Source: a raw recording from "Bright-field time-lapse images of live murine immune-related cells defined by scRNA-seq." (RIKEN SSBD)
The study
The depositors filmed single live mouse cells, then isolated each with an automated cell picker and assigned its type by single-cell RNA sequencing. One set covers three cell lines (T cell, leukemia, hematopoietic progenitor), the other primary blood CD4+ T, CD8+ T and B cells.

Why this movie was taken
It is one recording of many in a collection pairing label-free movies with sequencing-defined cell types; it was not chosen for any event and may be uneventful. This cell was typed as the leukemia line; the lines were imaged as a mixture (inferred from the file name). Greyscale transmitted light, one focal plane, Nikon Ti2-E, 20x objective. There is no reporter: brightness is optical contrast and depends on focus. 30 frames, 1 min apart, 0 to 29 min. The field is a 32 x 32 µm crop, enlarged 4x to 400 x 400 pixels (0.08 µm per pixel), with fixed contrast and no averaging or dropped frames. The crop appears re-centred on the cell (inferred), so travel cannot be measured. No treatment or control is recorded; medium, temperature and substrate are unknown.

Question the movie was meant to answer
What do the outline, size and internal texture of this live cell look like over 29 min, and do they change?

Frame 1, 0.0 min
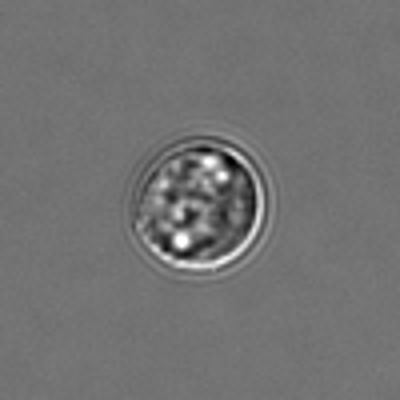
This is a single live mouse leukemia cell, a blood-lineage cell that normally grows in suspension. In such cells an actomyosin cortex under the plasma membrane holds the body round, ion pumps and channels set its volume, and a large nucleus leaves limited cytoplasm for mitochondria, vesicles and lipid droplets. Motors and cortical flows keep these contents moving, and the cortex can loosen locally into blebs or protrusions. With no reporter, the contrast comes from differences in refractive index, so the movie can test whether shape, volume and internal organization hold steady over 29 minutes, but not which molecules are responsible.

At the start the cell is nearly spherical and about 10 µm across, smooth around most of its circumference, with no spread lamella or uropod. This suggests fairly even cortical tension and little adhesion. The lower left margin is interrupted by a small irregularity, perhaps a membrane ruffle or bleb, so the surface may already be active there. The interior is coarsely granular, and three highly refractile bodies lie in its outer half, probably lipid droplets or vesicles, though focus also affects their brightness. I cannot trace a nuclear envelope or see condensed chromosomes, so the cell-cycle stage is open. The intact outline fits a living cell, but one frame cannot prove viability.

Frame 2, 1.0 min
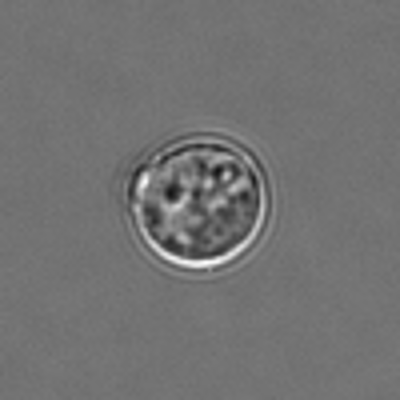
The cell has pushed out a low, broad bulge on its upper left flank within a minute, so its surface is active rather than uniformly taut. The bulge is a few micrometres wide and less than 1 µm high, and a shallow notch marks where it meets the rounded body. It is probably a bleb: where the cortex weakens or detaches from the membrane, internal pressure can swell the surface within tens of seconds in other cells. A blunt actin-driven protrusion, or rotation bringing an existing bump into profile, would look similar. The small irregularity at the lower left has smoothed out, and I cannot tell whether it is the same structure moved.

The rest of the outline stays round at about 10 µm, which argues against a large volume change. The granules are rearranged and the three refractile bodies no longer stand out as they did, consistent with cytoplasmic movement, whole-cell rotation or a focus shift.

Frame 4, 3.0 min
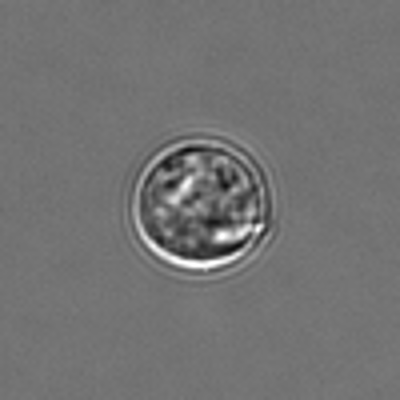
The cell has taken back its first bulge and deformed at a new place, so its surface is changing locally and reversibly within minutes. By 2 min the upper left swelling has sunk to a faint trace at the margin, and by 3 min that flank is smooth. This strengthens the bleb reading: in other cells, actin reassembles beneath a bleb's membrane and myosin contraction draws it in over about a minute or two. The cell rolling, which would turn the bulge out of profile, is still possible.

At 3 min a small, angular bump, well under 1 µm high, has appeared on the lower right flank. A highly refractile band about 4 µm long runs inward from it, perhaps a membrane fold, clustered organelles or a bulge seen obliquely. The granules form a new pattern in each frame, too different to match individually, so organelle movement cannot be separated from rolling. The body remains round and about 10 µm across, without sustained swelling or shrinkage.

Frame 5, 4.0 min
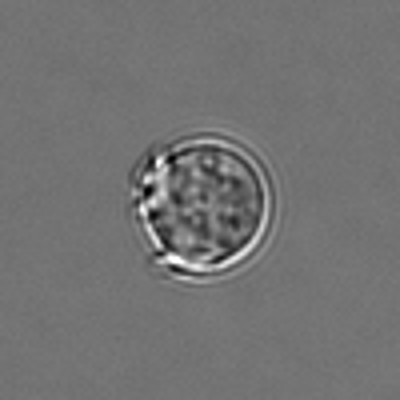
The cell's surface activity is now concentrated on one side: its left flank has broken into a row of small knobs and dents over about 5 µm, while the right side has become smooth again. A separate small projection, about 1 µm long, stands at the lower left, with a straighter stretch of margin between it and the knobs. These finer, clustered features look more like membrane ruffles or several small blebs than the single broad bulge at 1 min. Locally active actin or a patch of weakened cortex could produce either.

The bump and refractile band of 3 min are gone. They may have been retracted or dispersed, but if the cell rolled, an already ruffled patch could simply have come into profile, so this need not be new polarity. The interior is finer and lower in contrast, which a focus shift could also cause. With the body still about 10 µm across and mostly smooth, nothing here indicates apoptotic shrinkage or whole-cell blebbing.

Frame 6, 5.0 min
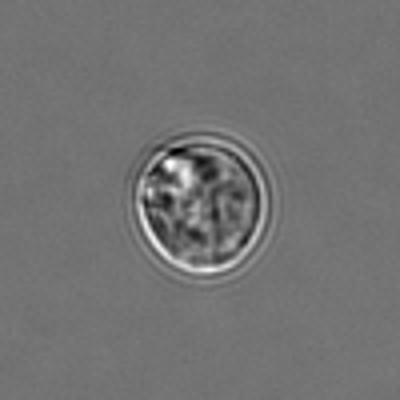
The cell has lost all of the knobs on its left flank and the lower left projection within a minute, leaving a smooth outline that is slightly egg-shaped. Either the cortex pulled these folds back in, as actin and myosin do with blebs and ruffles in other cells, or the cell rolled and carried them out of profile. The margin that was straight between the knobs and the projection at 4 min is still flattened at the lower left, which favours retraction in place.

The interior leaves rolling possible. Strongly refractile patches, spread over about 2 to 3 µm, now lie just inside the upper left margin, beside the former knobs, and the texture is coarser on that side than on the right. This could be the ruffled patch seen face-on above or below the cell body. Organelles gathered under a retracted patch, or a focus shift, could look similar. A small dark break in the rim at the upper left suggests the surface there is not fully even.

The body is about 6% longer than wide but its mean diameter remains about 10 µm, so the cell lost its surface relief without a clear volume change.

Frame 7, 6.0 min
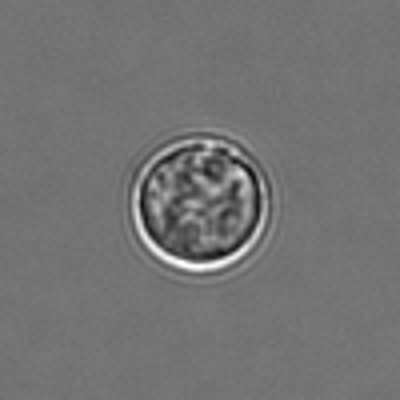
The cell is round again, its flattened lower left flank filled out, but its one uneven stretch of surface now lies in a different place. The margin at the upper left, broken at 5 min, is smooth. A run of small beads and breaks, about 3 to 4 µm long, now interrupts the rim from the top to the upper right, with a slight flattening beside it. Cortical tension probably restored the round outline. The cell may have rolled and carried the same rough patch around, or one patch may have been smoothed while a new, shallow ruffle or set of tiny blebs formed. One-minute sampling cannot separate these.

The strongly refractile patches have not moved with the rim as a recognizable group, so simple rotation within the image plane is not well supported. They may have dispersed or left the focal plane. The granules are now more evenly spread, and the dark line inside the rim is more continuous, which a focus shift could also produce. The diameter is unchanged, giving no sign of a volume change.

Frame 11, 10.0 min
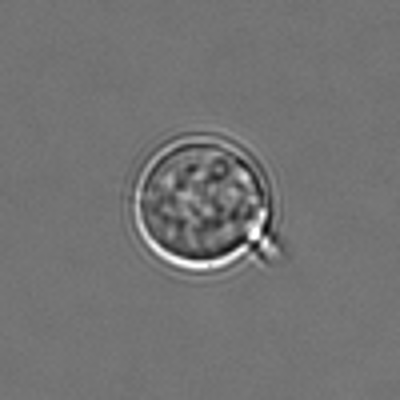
The cell is now throwing out sharper, larger protrusions, mostly on its right side, and withdrawing them within about a minute. Angular corners formed at the upper left and upper right at 7 min. A frayed fringe nearly 5 µm wide then covered the right flank at 8 min and had largely gone by 9 min, leaving small irregularities along the upper margin and a slight corner at the lower left. At 10 min a narrow projection reaches about 2 µm beyond the lower right margin, with a highly refractile base. Pointed, frayed shapes suggest actin-driven ruffles or spikes more than smooth blebs, though adhering material could resemble the latest one.

A ring-shaped body about 2 µm across, possibly a vesicle or vacuole, lies at nearly the same upper right position at 7 and 10 min, with a fainter ring there at 6 min. It cannot be followed through 8 and 9 min, and the granules around it form a new pattern each minute, so it may not be one body and is weak evidence against rolling. The changing shapes at the edge still fit a cortex that activates locally at shifting sites. The rounded body remains about 10 µm across, without lasting elongation or shrinkage.

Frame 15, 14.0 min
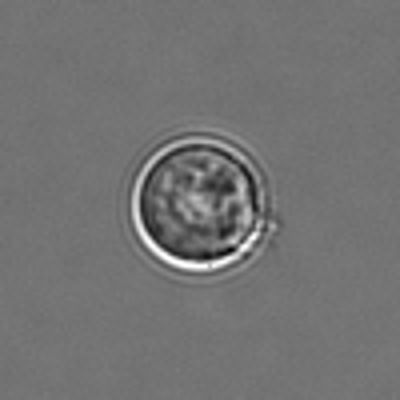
The cell keeps throwing up short-lived folds, at times on more than one side at once. By 11 min the 10 min projection is gone from the lower right. A ragged fringe with a small spike edges the right flank instead, while a refractile band about 3 µm long runs inward from the left margin. At 12 min the upper right is ruffled, a knob sits at the lower left, and the body is slightly oval. By 13 min the margin is almost smooth, but a similar band crosses the interior; by 14 min it has gone and a small fringe roughens the lower right.

The bands may be ruffles seen face-on, since the one at 11 min meets the margin and the 3 min band met a bump. Their quick loss does not settle this, because the granules also change pattern each minute; regrouped organelles or a focus shift remain possible. Repeated actin assembly and collapse could drive the edge folds. A dark patch at the upper right at 11, 12 and 14 min modestly supports a steady interior, though the ring-shaped body is no longer recognizable. The cell is round again at about 10 µm.

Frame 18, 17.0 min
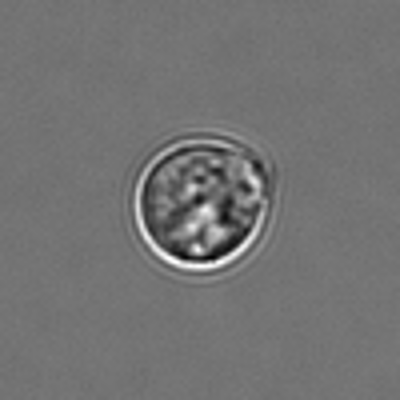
The cell is keeping its surface activity on one flank for longer than before, though the form changes each minute. The lower right fringe of 14 min gives way at 15 min to a tapering projection about 2 µm long on the right, with a refractile arc just inside its base. By 16 min only a low, smooth bulge about 5 µm wide remains, and at 17 min a rougher swelling rises less than 1 µm at the upper right, where the rim is broken. Pointed projections suggest actin assembly, while the smooth bulge looks more like a bleb, so the cell may use both.

Activity thus shifts from lower right to upper right. The granules do not turn as a recognizable pattern with it, so rotation within the image plane is not supported, although rolling out of that plane cannot be excluded. Because this side has been active repeatedly since 7 min, a weak right-sided bias is plausible.

Refractile patches now fill the lower interior, perhaps folds or regrouped organelles. The body stays about 10 µm.

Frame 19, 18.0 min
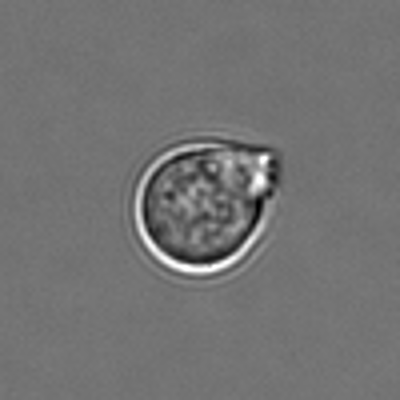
The cell has concentrated its activity at the upper right, turning the low, rough swelling of 17 min into a blunt protrusion about 3.5 µm wide that reaches roughly 2 µm beyond the rounded body. This is its clearest polarized shape so far, a teardrop. The upper margin is drawn out almost straight toward the tip, while the lower side meets the body at a sharp notch.

The leading edge is scalloped into small knobs, with highly refractile material just behind. Actin assembly probably pushes out folded membrane here; a cluster of small blebs driven by internal pressure could look similar. Growth from the site already rough a minute earlier favours local activation over rolling, and strengthens the case for a right-sided bias.

The rest of the margin is smooth and the body still about 10 µm across, so only part of the cortex is remodelling. The patches in the lower interior have given way to finer granules, making transient folds or a focus change likelier than stable organelle clusters.

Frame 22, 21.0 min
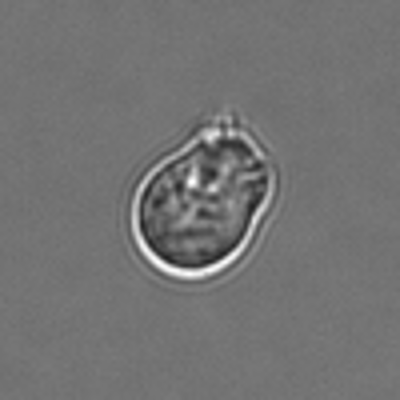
The cell has turned its surface activity into whole-body polarization, moving from a small protrusion at the upper right to a pear shape about 12 to 13 µm long with a shallow waist. At 19 min the active front spread along the top and right, with a separate knob on the right flank. By 20 min it had gathered into a ruffled cap about 5 µm wide, with the edge of the rounded body still visible beneath it. By 21 min that boundary is gone and granular contents extend into a broad, smoother lobe, leaving a small fringe at its tip.

Probably actin or blebbing built the cap first, then cortical contraction at the rear drove cytoplasm into it, as in amoeboid polarization of other leukocytes. The waist resembles early cytokinesis, but the unequal lobes and ruffled tip argue against it. A ring-shaped body holding its place at 18 and 19 min disfavours rolling. Four minutes on the same side makes my "weak bias" too cautious, though locomotion cannot be judged here.

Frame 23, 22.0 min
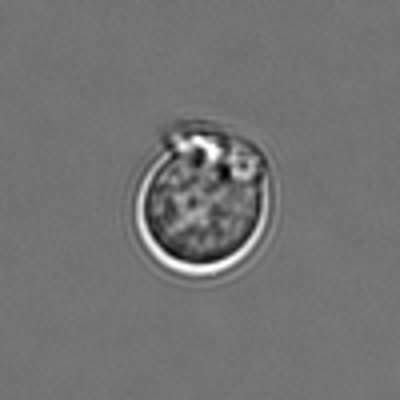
The cell has lost its pear shape within a minute, but its upper side remains the active one. The waist and granule-filled lobe are gone and the lower body is round and smooth again, about 10.5 µm across. Cortical contraction probably drew the lobe back, returning cytoplasm to the body and leaving surplus membrane in folds, though the lobe could also have tipped out of the focal plane. Regaining a single round outline further weakens the cytokinesis reading. The whole-body polarization I described at 21 min was either transient or is now partly hidden by tilt.

A ruffled cap about 8 µm wide now spans the top and upper right, with a thin, uneven margin and a strongly refractile fold about 3 µm long. Beside it lies a ring-shaped body about 2 µm across. It could be a small bleb seen face-on, a vacuole, or a macropinosome closed from a ruffle, but no engulfment is visible and its identity with earlier rings is uncertain.

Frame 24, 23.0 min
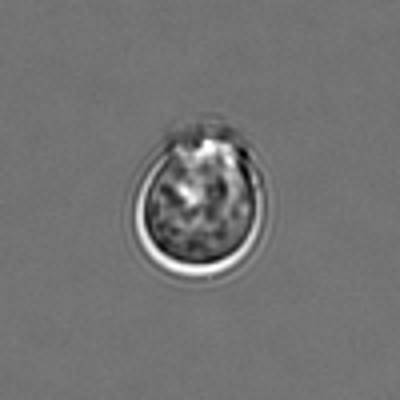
The cell keeps its active front at the top, but has gathered it into a narrower region. The ruffled cap has shrunk from about 8 to 6 µm wide, its right shoulder has been drawn in, and the upper body now tapers toward it. Cortical contraction along the right flank probably pulled this surface back while actin assembly or small blebs kept the top folded. A faint, ragged margin still extends about 1 µm beyond the refractile folds there, and below the lost shoulder the right margin is doubled and bulges faintly.

The ring-shaped body is gone. Loss within a minute, together with the shoulder it occupied, favours a bleb or fold over a stable vacuole, though it may have left the focal plane. A new refractile streak about 2 µm long lies deeper in the cell, either a fold seen face-on or clustered organelles.

The smooth lower body remains just over 10 µm wide, so polarity persists in milder form without clear shrinkage.

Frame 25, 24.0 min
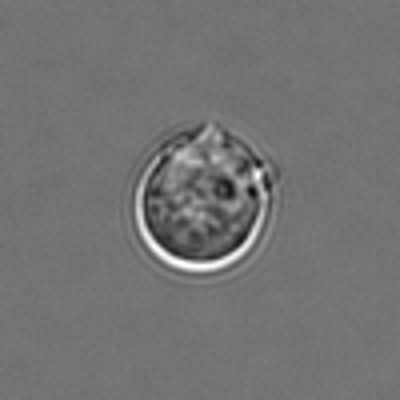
The cell has largely dismantled its ruffled cap and rounded up again, leaving activity at two small sites. The 6 µm cap is reduced to a pointed peak about 1 µm high, with a fold running inward from it, and both shoulders have filled out. Probably the actin supporting the cap disassembled while cortical tension smoothed the surplus membrane. A thin outer margin still lies beyond the fold on the upper left, perhaps the remains of the cap or a shallow bleb.

On the right flank, a refractile knot about 2 µm long now rises slightly, where the margin already bulged faintly at 23 min. That continuity favours local cortical remodelling over rolling.

A ring-shaped body about 1.6 µm across lies well inside the cell, near a less distinct dark patch at 23 min. It may be a vacuole coming into focus; its link to earlier rings is uncertain. The deep streak is gone, so it was probably a fold or out-of-focus material. The body remains about 10.5 µm wide, without lasting polarization or shrinkage.

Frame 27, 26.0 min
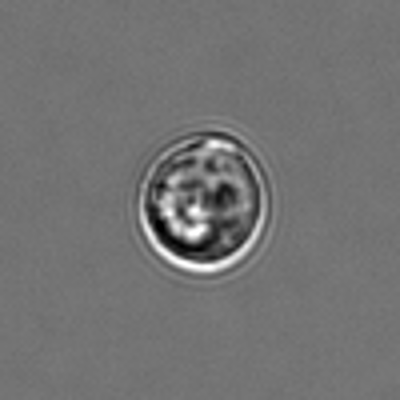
The cell has moved its surface activity from the top to the right flank and then withdrawn it, regaining a smooth outline by 26 min. At 25 min the 24 min peak has flattened and the right flank, already raised, is drawn into a cone with a faint tip. Straight margins running into the cone suggest actin assembly pushing at one point; a minute later it is gone, probably retracted by cortical tension.

A smooth outline need not mean a resting cortex. At 26 min a refractile strip about 2.5 µm long remains under the top margin, and strongly refractile patches with a dark arc fill the lower left. These may be folds or a protrusion above or below the body, though regrouped organelles or a focus shift could contribute.

The ring-shaped body becomes a dark crescent and then a dark patch, in nearly the same place. This favours a persistent vacuole and weakens rolling. The cell is now slightly oval, about 10 by 11 µm, without clear shrinkage.

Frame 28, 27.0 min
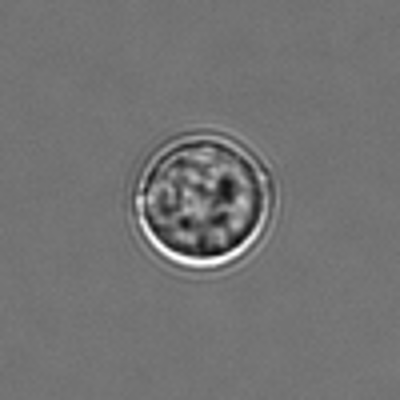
The cell has relaxed to its roundest form since the pear shape of 21 min, about 10.5 µm across, as the slight ovalness of 26 min disappears. The strip under the top margin has faded, and the strongly refractile patches and dark arc at the lower left have given way to a finer, more even mottling. Their loss within a minute, along with the rounding, suggests they were mostly membrane folds or a protrusion above or below the body, now smoothed by cortical tension. A focus change could also soften them.

The cortex is not fully quiet: a tiny bead interrupts the left margin and a slight corner marks the upper right, probably small ruffles or blebs starting or remnants being withdrawn.

The dark patch, now elongated and nearly 2 µm long, stays in almost the same place. This supports a persistent vacuole and again argues against rolling, although its identity is not certain. Nothing indicates sustained shrinkage.

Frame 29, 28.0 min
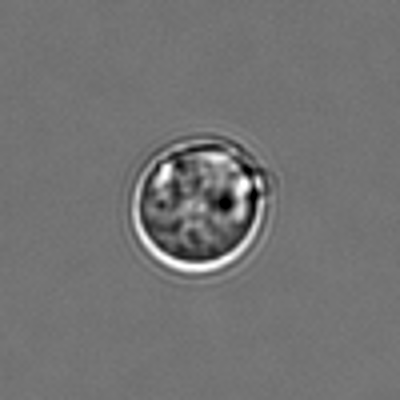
The cell has reactivated its cortex along the upper right, ending the brief smooth phase of 27 min. A knob about 1.5 µm wide, bounded by two dark notches and rising less than 1 µm, now stands where the margin showed only a slight corner. That corner was therefore probably a protrusion starting, and its fixed place favours local cortical activation over rolling. From the knob to the top, the margin is doubled, suggesting a shallow ruffle or a thin bleb lifted off the cortex.

Refractile patches inside the knob, under the top and at the upper left are probably folds seen face-on, though a focus shift could brighten them. The bead on the left margin is gone, so activity again favours the right side.

The dark patch is now rounder, about 1.3 µm across, and has shifted less than 1 µm within the cell, consistent with a vacuole drifting. The lower margin remains smooth and the body about 10.5 µm across, without shrinkage.

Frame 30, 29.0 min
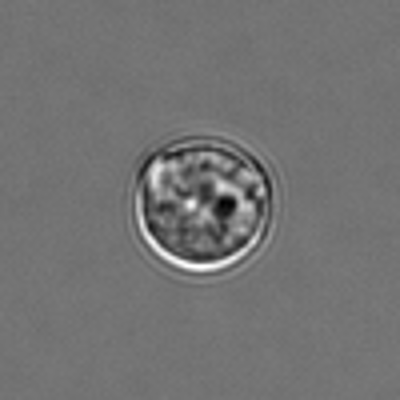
The cell has smoothed its upper right knob into a broad, gently curved flank within a minute, closing the notches and ending the movie nearly round. The right flank looks slightly fuller than the opposite side, so the knob probably spread into a shallow bleb while cortical tension evened its surface; full retraction with a slight tilt would look similar. A double margin still runs along the top and upper right, so some membrane may remain folded or lifted off the cortex.

The refractile patch at the upper left persists, now against the margin, so it may be a longer-lived fold. The dark patch keeps its place but looks larger, about 1.7 µm across, consistent with a vacuole that swelled or came into focus.

Over 29 minutes, the cell repeatedly deformed and recovered its round shape, most often favouring the right or upper side, without lasting polarization or division. Its diameter of about 10 to 11 µm gives no sign of sustained shrinkage, and its repeated remodelling fits a living cell with an active cortex.

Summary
A suspended leukemia cell is normally held round by its actomyosin cortex, with spare membrane stored in folds. Local actin assembly can push the surface out, and a weakened cortex can let internal pressure raise blebs; contraction then draws both back, in other cells over 1 to 2 min for a bleb (PMC4632591). No reporter identifies these molecules here, but the shape changes fit that cycle.

The cell began nearly spherical, about 10 µm across. From 1 to 6 min it raised small bulges and knobs at scattered sites and smoothed them within a minute or two, as at 5 min. From 7 min its protrusions grew larger and sharper, mostly on the right. At 18 min a scalloped protrusion reached about 2 µm beyond the body, and by 21 min the cell was pear-shaped, 12 to 13 µm long. It rounded at 22 min but kept a ruffled cap, reduced to a peak and a side knot by 24 min. Briefer deformations followed, and it ended nearly round at 29 min.

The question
The movie answers this partly. The outline clearly changes: it is nearly round at 0, 6 and 29 min, protrusive at 18 and 24 min, and most elongated at 21 min, and each large deformation reverses. The rounded body stays about 10 to 11 µm wide, so no sustained swelling or shrinkage is visible; a single plane cannot measure volume. The texture also changes, from coarse at 0 min to finer at 18 min and coarse again at 29 min, but focus, folds seen face-on and organelle movement cannot be separated. The granules never turn as a recognizable pattern, so rotation within the image plane is not supported, but rolling out of that plane cannot be excluded. Repeated remodelling fits a living cell. Division and directed travel are not shown.

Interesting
From about 8 min, activity favoured the right or upper side, while the lower margin stayed mostly smooth after 18 min. This could be an unstable front opposite a more contractile rear. I am moderately sure of the bias, less of its cause; tilt could hide activity elsewhere. Three-dimensional imaging of F-actin and myosin reporters would test it.

Pointed, frayed protrusions alternated with smooth bulges, notably at 15 and 16 min, so the cell may switch between actin-driven protrusion and blebbing. Confidence is low to moderate. In T cells, lowering Arp3 disrupts lamellipodia and leaves blebs dominant (PMC7028084). Imaging membrane and actin every second would show whether membrane lifts off first; inhibiting Arp2/3 or myosin should affect the two forms differently.

A dark, sometimes ring-shaped body could be followed from 24 to 29 min, drifting only about 1.4 µm within the cell. Its persistence is fairly secure, its identity is not: it could be a vacuole, a macropinosome formed during ruffling, a lipid droplet or a nucleolus. Rings seen earlier cannot be linked to it. Fluorescent dextran uptake with lipid and nuclear dyes, in z-stacks, would distinguish them.

